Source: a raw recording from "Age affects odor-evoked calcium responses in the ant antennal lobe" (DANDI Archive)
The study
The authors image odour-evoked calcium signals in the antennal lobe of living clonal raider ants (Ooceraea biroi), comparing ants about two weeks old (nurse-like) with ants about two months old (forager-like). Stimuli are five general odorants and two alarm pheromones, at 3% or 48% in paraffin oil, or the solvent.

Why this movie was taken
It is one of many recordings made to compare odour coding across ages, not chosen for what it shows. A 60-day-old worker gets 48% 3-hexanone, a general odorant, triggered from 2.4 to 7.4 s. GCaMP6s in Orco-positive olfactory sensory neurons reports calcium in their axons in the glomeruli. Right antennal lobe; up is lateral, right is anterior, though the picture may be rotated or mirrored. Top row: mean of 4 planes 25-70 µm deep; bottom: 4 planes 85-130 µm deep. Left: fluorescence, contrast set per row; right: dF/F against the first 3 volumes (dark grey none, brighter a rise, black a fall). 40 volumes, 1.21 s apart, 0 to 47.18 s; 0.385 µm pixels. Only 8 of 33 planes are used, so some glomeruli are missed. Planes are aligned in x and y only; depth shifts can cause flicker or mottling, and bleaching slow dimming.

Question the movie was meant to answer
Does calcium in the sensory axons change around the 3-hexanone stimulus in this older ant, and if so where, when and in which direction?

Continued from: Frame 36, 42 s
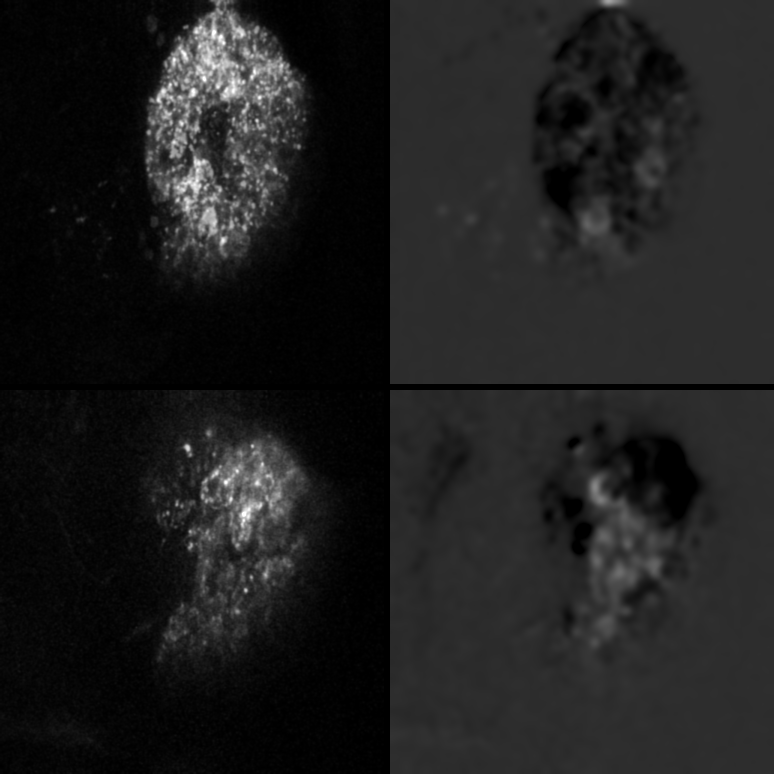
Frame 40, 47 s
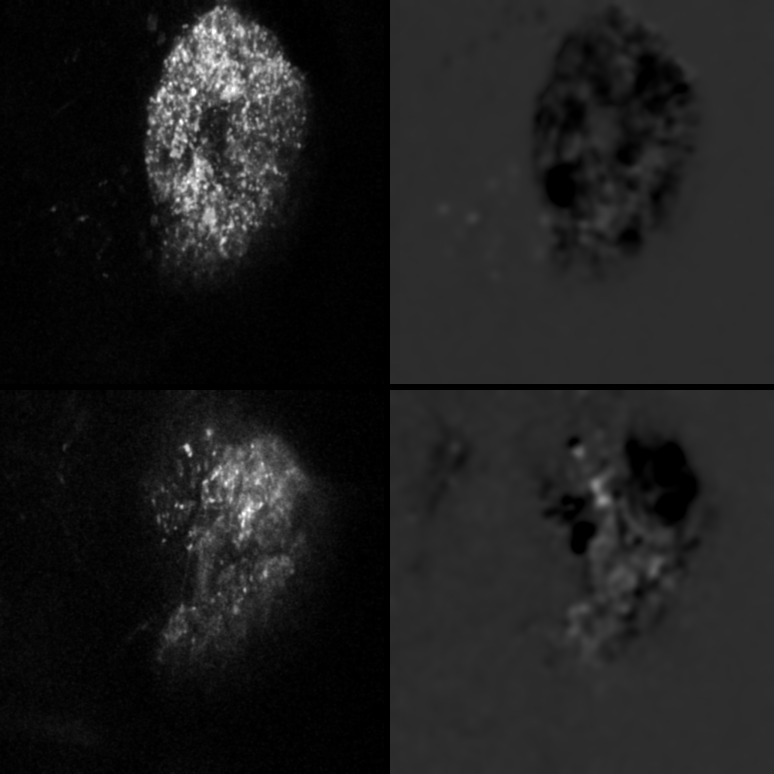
The sensory axons end the recording close to rest, with only a small calcium residue almost 40 s after the valve closed. From 42 to 45 s the medial and anterior shallow rings fade, and both are essentially gone by 46 s, together with the signal beyond the lobe's lateral tip. Such a joint change fits another focal shift, so the anterior patch's disappearance cannot be credited to clearance alone. By 47 s the central field is back at baseline, the lateral-posterior arc is a thin, broken streak and the anterior-medial field faint texture, both still 20 to 27% up. The lobe as a whole has dimmed by 12 to 14% since the start, probably from bleaching and drift, so the residue may be slightly underestimated.

The deep anterior-lateral loss only breaks up slightly at its edges, as expected from lasting deformation; inhibition could add to it.

Overall, the best-supported response to 3-hexanone is a calcium rise in a few deep terminal fields, starting around 5 to 6 s, strongest at about 8 to 11 s and fading slowly. The anterior shallow response is less certain, and no fall is convincingly inhibitory.

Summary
Orco-positive olfactory neurons carry odour signals from the antenna to antennal-lobe glomeruli, where spikes let calcium into their terminals and GCaMP6s brightens. Until about 2.4 s the axons showed only mottled noise. By 4 s the lateral half of the shallow lobe slid about 1 µm medially, probably with a depth shift, and the lateral margin lost signal. From 5 to 7 s, three compact terminal fields in the deep planes brightened: central, lateral-posterior and a smaller anterior-medial one. By 8 to 10 s a posterior-medial field and a weaker anterior shallow patch had joined, and the response peaked after the valve closed at 7.4 s, at roughly 75 to 115% above baseline in the deep fields. It then faded unevenly: at 30 s the central field was about half its peak, the anterior-medial field stayed above half until about 34 s, and the lateral-posterior arc was the largest residue at the end. Repeated depth shifts and later deformation made patches shrink, reopen or vanish. By 47 s only traces remained, alongside a broad deep anterior-lateral loss that had grown since about 12 s. Most of the shallow lobe never showed a convincing response.

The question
Yes for the rise, with limits. Calcium rises in a few deep terminal fields, beginning around 5 to 6 s, strongest at about 8 to 11 s and outlasting the odour command. The frames from 6 to 10 s are the best evidence: compact patches grow while the lateral losses barely change. A second 3-hexanone trial in the same ant supports this: the central, anterior-medial and anterior shallow sites rise again with similar timing, though the lateral-posterior site hardly does, perhaps because the planes sampled differ. An ethylpyrazine trial in that ant shows no comparable rise. No fall is convincingly inhibitory; the anterior-lateral region also dims in the ethylpyrazine trial.

Movement limits this answer. The deep fluorescence at 7 and 16 s shows a different cross-section from 0 and 47 s, so displacement contributes to the apparent size and recovery of the rises. Exact response size, decay time and glomerulus number cannot be trusted, and without a solvent trial or a younger ant this recording cannot settle odour specificity or an age effect.

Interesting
1. The lateral-posterior terminals form an arc around a dim core, most clearly at 16 and 30 s. Sensory endings may occupy a glomerulus's outer shell, leaving the core to other neurites; in hornets, sensory axons enter through the glomerulus's outer rim (PMC5469875). I am moderately confident; co-labelling sensory axons and projection neurons at high resolution would test it.

2. The deep signal outlasts the valve by more than 20 s, whereas in flies most sensory axon rises fall rapidly after odour ends (PMC5960692). The central field weakens before the anterior-medial field and the lateral-posterior arc. Lingering odour, sustained receptor drive or differing calcium clearance could explain this. I am fairly sure of the persistence but less sure of the difference, because movement alters the central field most. Measuring odour at the antenna and repeating the trial with motion-corrected full volumes would separate these explanations.

3. The brain shifts by 4 s, soon after the odour trigger, then repeatedly. In this ant's other 3-hexanone trial a shift came near 6 s, but its ethylpyrazine trial showed only a brief one near 10 s. The ant may be reacting to odour or airflow, or moving spontaneously. My confidence in a link is low. Solvent and no-air trials, with body video and a calcium-independent reference fluorophore, would test it and expose false calcium changes.

